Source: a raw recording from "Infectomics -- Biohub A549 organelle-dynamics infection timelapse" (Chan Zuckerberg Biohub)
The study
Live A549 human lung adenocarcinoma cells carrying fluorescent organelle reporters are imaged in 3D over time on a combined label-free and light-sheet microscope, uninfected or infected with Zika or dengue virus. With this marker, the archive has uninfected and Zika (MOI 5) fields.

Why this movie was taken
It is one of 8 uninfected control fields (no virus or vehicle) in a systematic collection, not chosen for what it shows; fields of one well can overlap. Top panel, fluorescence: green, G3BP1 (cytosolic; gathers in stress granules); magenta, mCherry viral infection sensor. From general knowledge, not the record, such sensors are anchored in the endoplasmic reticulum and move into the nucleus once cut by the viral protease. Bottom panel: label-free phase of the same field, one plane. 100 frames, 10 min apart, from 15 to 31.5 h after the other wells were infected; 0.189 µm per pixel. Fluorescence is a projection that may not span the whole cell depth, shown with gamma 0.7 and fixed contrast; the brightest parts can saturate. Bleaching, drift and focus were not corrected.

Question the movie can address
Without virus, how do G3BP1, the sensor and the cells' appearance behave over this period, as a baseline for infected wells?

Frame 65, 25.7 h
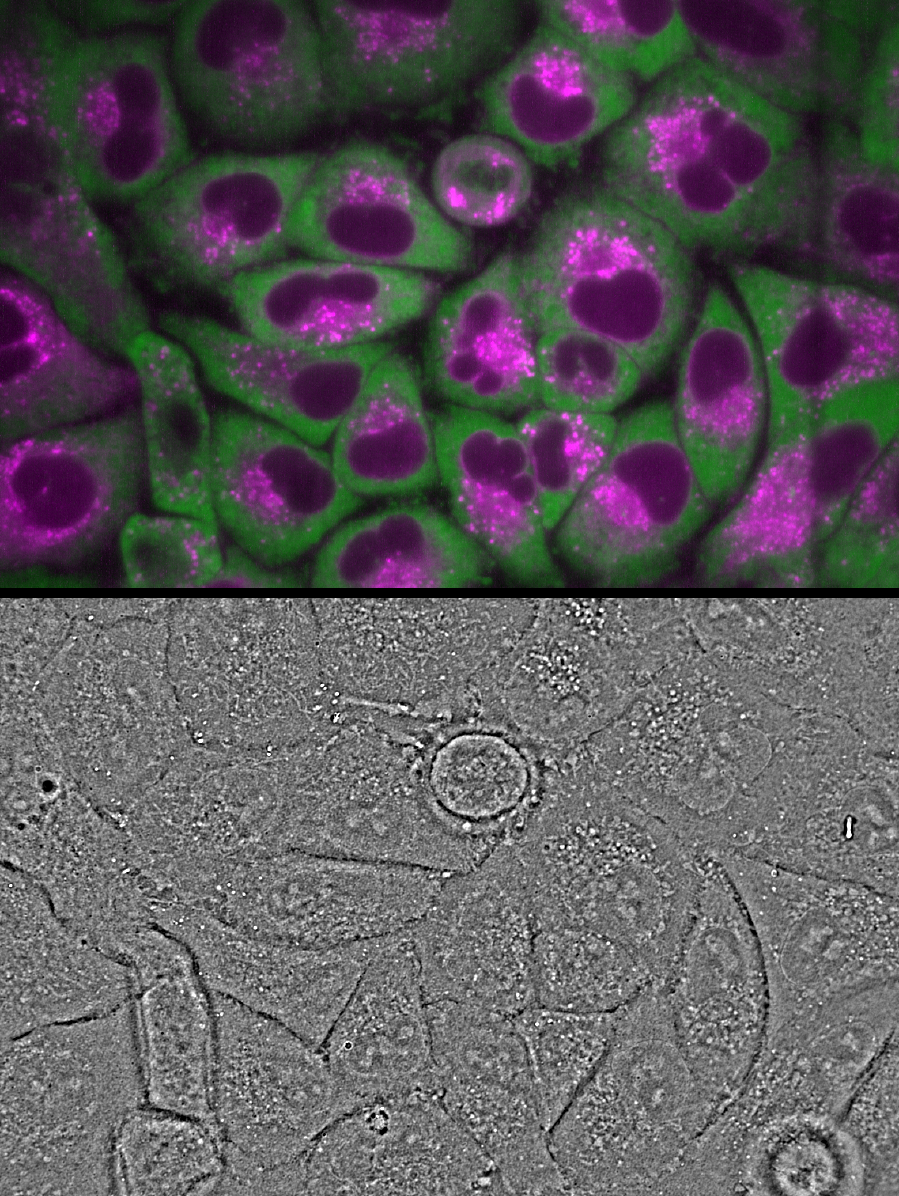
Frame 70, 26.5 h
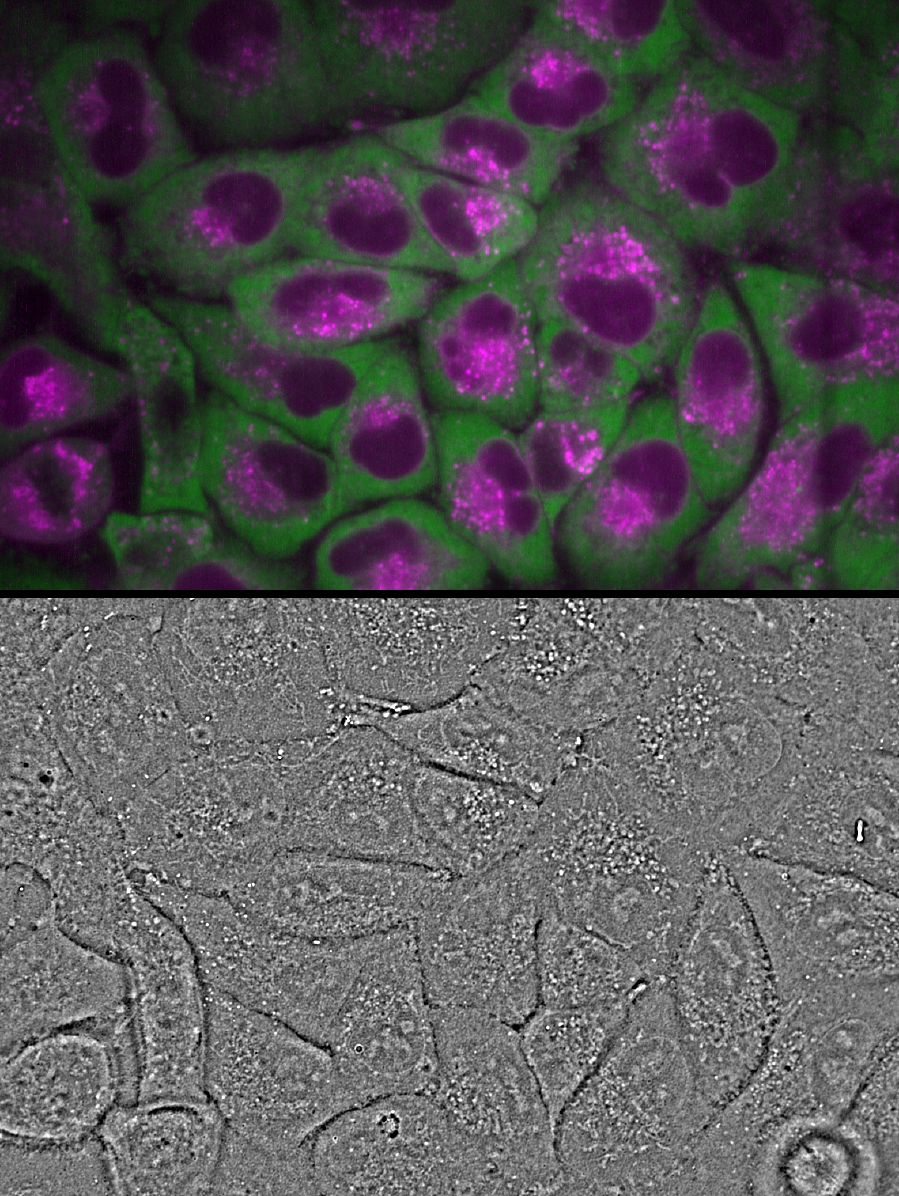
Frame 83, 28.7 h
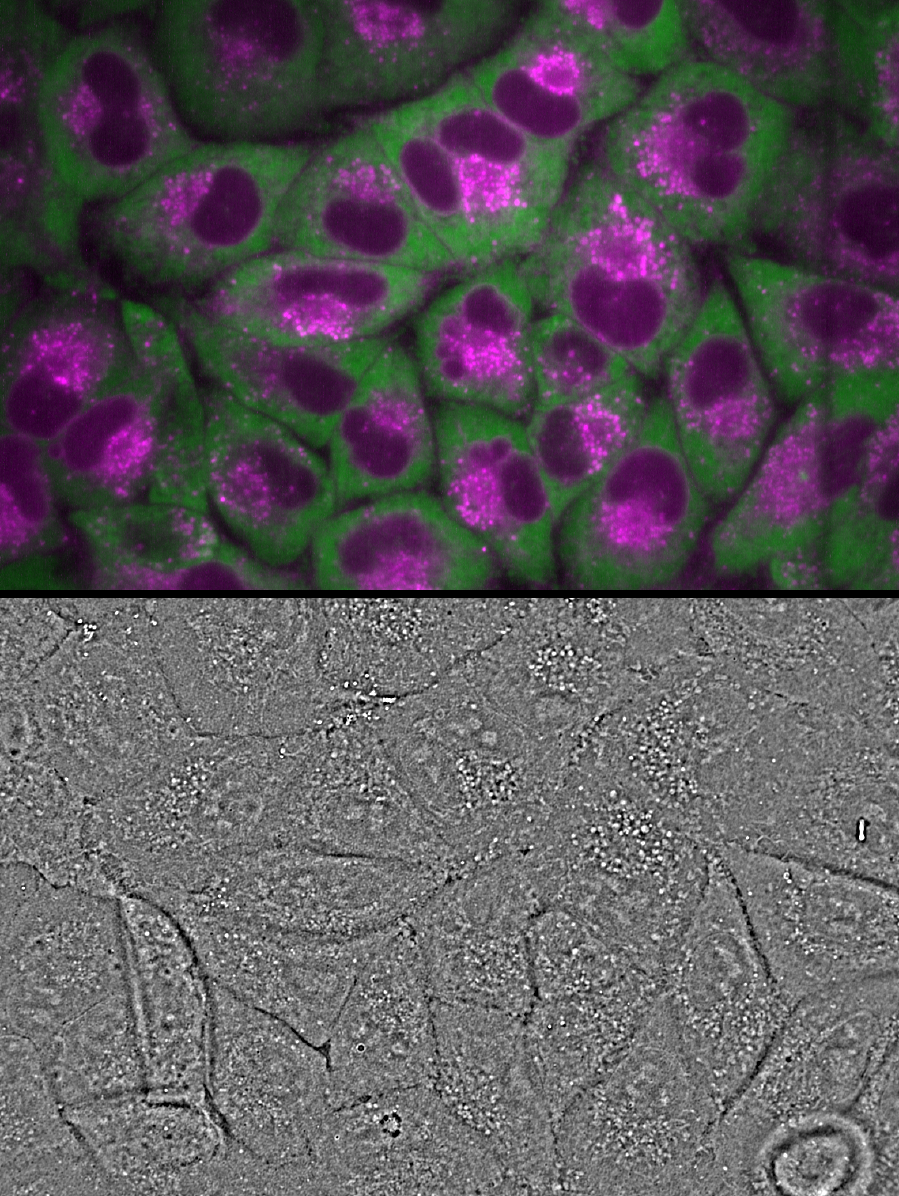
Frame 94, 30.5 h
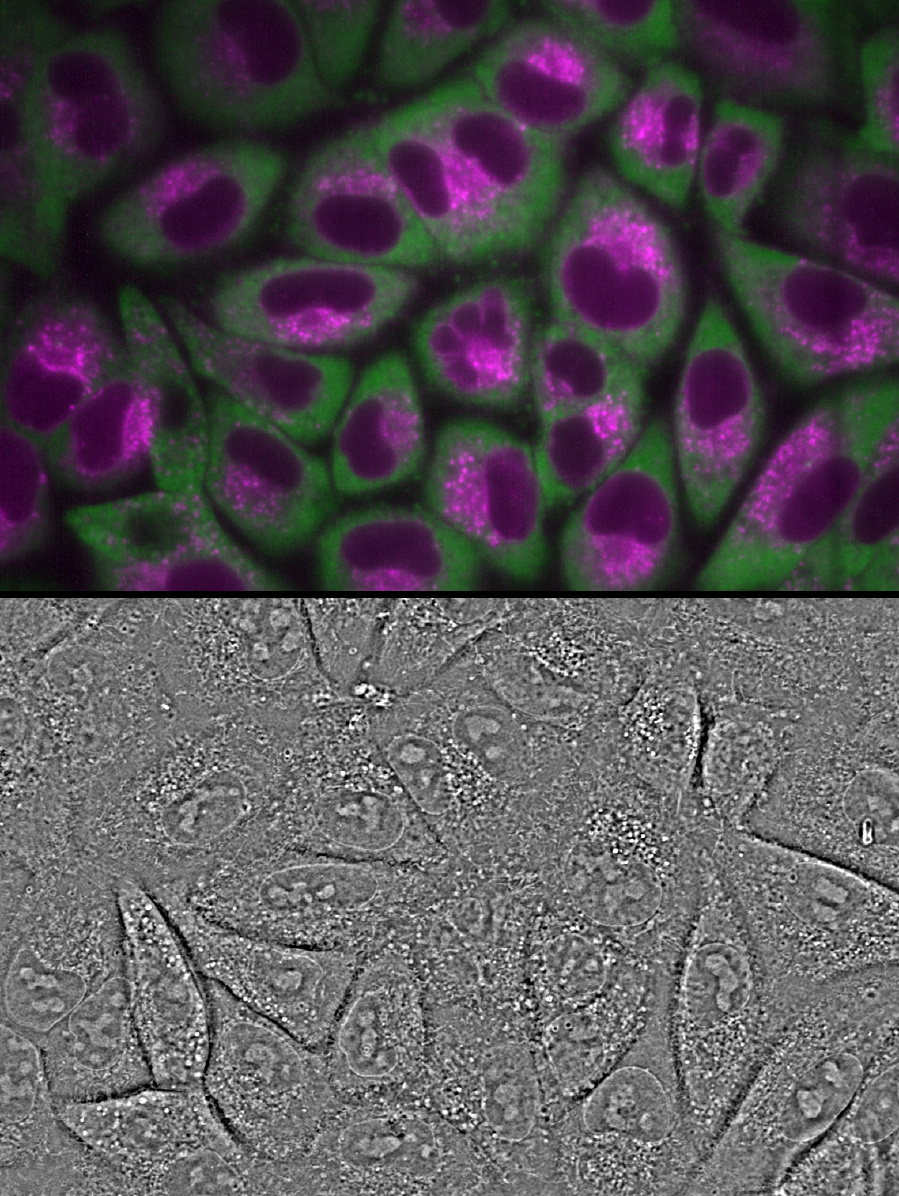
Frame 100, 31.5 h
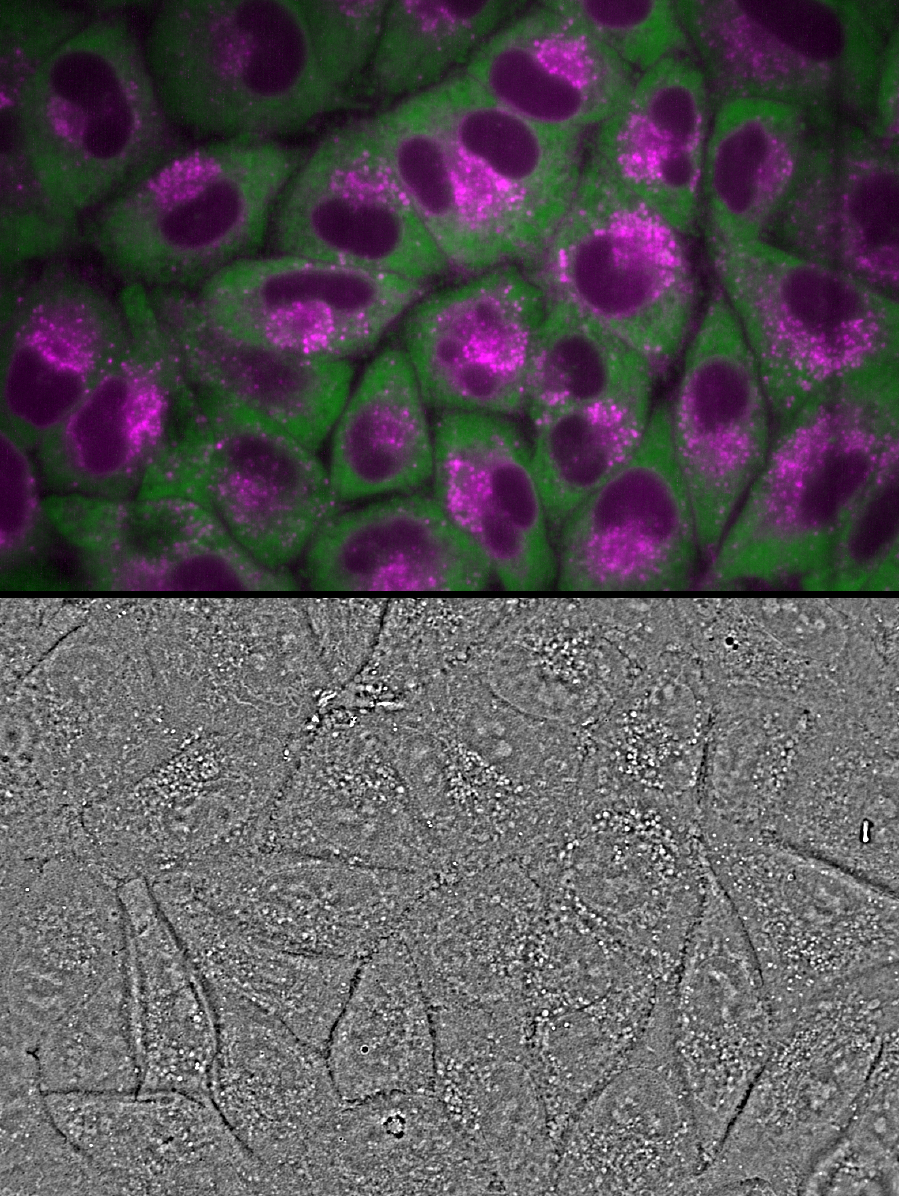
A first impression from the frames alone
Two daughters form a sharp border, then lose it and share one vesicle hub. Frames: the mother splits at 25.8 h. By 26.0-26.2 h both daughters are spread, with nuclei that exclude G3BP1 and with sensor puncta mostly on the sides facing each other. The border is sharp until about 26.8 h, gone by 27.2 h, and does not return through 31.5 h. Two nuclei then flank one puncta cluster in continuous G3BP1-filled cytoplasm. Knowledge: furrow regression before abscission makes binucleate cells. Inference: the border is lost about an hour after furrowing, when the cells already look like interphase cells, so this is probably late abscission failure. It gives a virus-free route to multinucleate cells and could be mistaken for virus-induced fusion. The inward-facing puncta might be an early sign of failure, because pairs that stayed separate often kept puncta on outer flanks.

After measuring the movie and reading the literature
Newborn sister cells appear to merge again
In an uninfected control culture, one of ten lung cancer cell divisions followed in one movie seems to have undone itself: about 70 minutes after splitting, the border between the two spread daughters vanished within ten minutes and left what looks like one cell with two nuclei.

Membrane continuity, an uncut bridge and a cause cannot be tested in these files, which hold a projection and one phase plane without membrane, midbody or DNA markers. What follows rests on one pair out of ten divisions followed in this movie.

The mother rounds up by frame 64 and is pinched in two at frame 66 (25.8 h). Within 10-20 min both daughters have flattened, have nuclei that exclude G3BP1, and are parted by a line in phase and fluorescence. For about an hour they look like any newborn pair.

The line then goes. In phase it is seen through frame 72 and not at frame 73; over its left and middle the minimum grey level moves from 17-73 to 80-97, while farther right the test could not tell before from after. In G3BP1 only a stub at the right edge remains at frame 73, and it withdraws over the next two frames. The puncta of both halves join one cluster beside the nuclei, and no border is seen again to frame 100. Focus, drift, brightness and repeated frames do not explain it.

Late furrow regression through an uncut bridge is the best reading, about 0.85. Overlap is the serious rival. A projection can hide a border: in another movie one fades and comes back. Two measurements lean that way or are unhelpful: the lower half stayed 1.4 times richer in G3BP1 for some 20 min after the line went, then evened out only for a while, and the G3BP1 dip statistic rose again at frames 76-78 without a visible border. Loss in phase, the retracting stub and 4.5 h without return favour regression. Fusion after complete separation is not excluded.

The other nine divisions, two partly off-field, stayed separate, as did ten pairs followed closely in four other uninfected movies, two of them from the same well. No rate follows from one event.

The proposed warning sign, puncta facing each other, fits the failing pair alone among eight measured, but one case in eight can be chance and the nuclear centres were rough.

No source paper exists for the record. The nearest work opened is on fibre-treated lung carcinoma and RPE-1 cells whose daughters rejoin hours after division; untreated hepatocyte organoids do so too, and cells with chromatin bridges later. What is left is practical: in these control wells one cell became apparently binucleate by failed division without virus, so a binucleate cell in an infected well is not by itself evidence of fusion.

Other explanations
1. Overlap: one daughter slides over the other and hides the border, about 0.11. It is a real hazard of a projection: in field_B_1_000001 a border faded at f68-80 and was sharp again at f84-94, and the slow G3BP1 evening-out fits it. Against: sudden loss in single-plane phase too, the retracting stub, pooled puncta, no return in 4.5 h.
2. Fusion of fully separated sisters after the bridge was cut, about 0.03: not excluded by pixels, no positive evidence.
3. Focus, drift or splice: below 0.01.
4. Virus effect: the field is recorded as uninfected and the sensor stays outside the nuclei.

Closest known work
Nearest: PMC4891019 (opened, passages): in chrysotile-treated RPE-1 and LC-HK2 cells, daughters with a bridge come back together into one bi- or multinucleate cell after 1.5, 3 or 7 h. Same: filmed late regression, including in a lung cancer line. Differs: fibre-treated, and the passages read do not mention A549.
PMC11090133 (opened, passages): human hepatocyte organoids, 5-8% of M phases give a binucleate cell by regression after midbody formation. Same: late regression without treatment. Differs: another cell type, with membrane and tubulin markers.
PMC3343085 (opened, passages): mammary cells with chromatin bridges become binucleate 4.6-12 h after anaphase. Differs: later, and with a seen bridge.
PMC5438690 (opened, passages): tumour spheroids; the sisters never separate in the case described.
PMC5192180, PMC12217976, PMC6702736: abstracts only; abscission defects and binucleate outcomes.
Left as new: only a single untreated A549 case in this archive's control wells; no new mechanism.

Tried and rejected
Automatic detection of mitotic cells gave mostly false tracks; divisions were picked by eye, so no rate is claimed. The fixed G3BP1 line profile became unreliable once nuclei and puncta crossed it and was backed by a phase line test by segment, which has no random-position noise control. G3BP1 mixing was inconclusive. A suspected second case in field_B_3_000001 (pair born about f57) kept at least part of its border to f100. In field_B_1_001001 one daughter of the pair born about f5 acquired a lobed or double nucleus while its sister was still seen apart at f10; the sister then left the crop, so that pair is not scored.

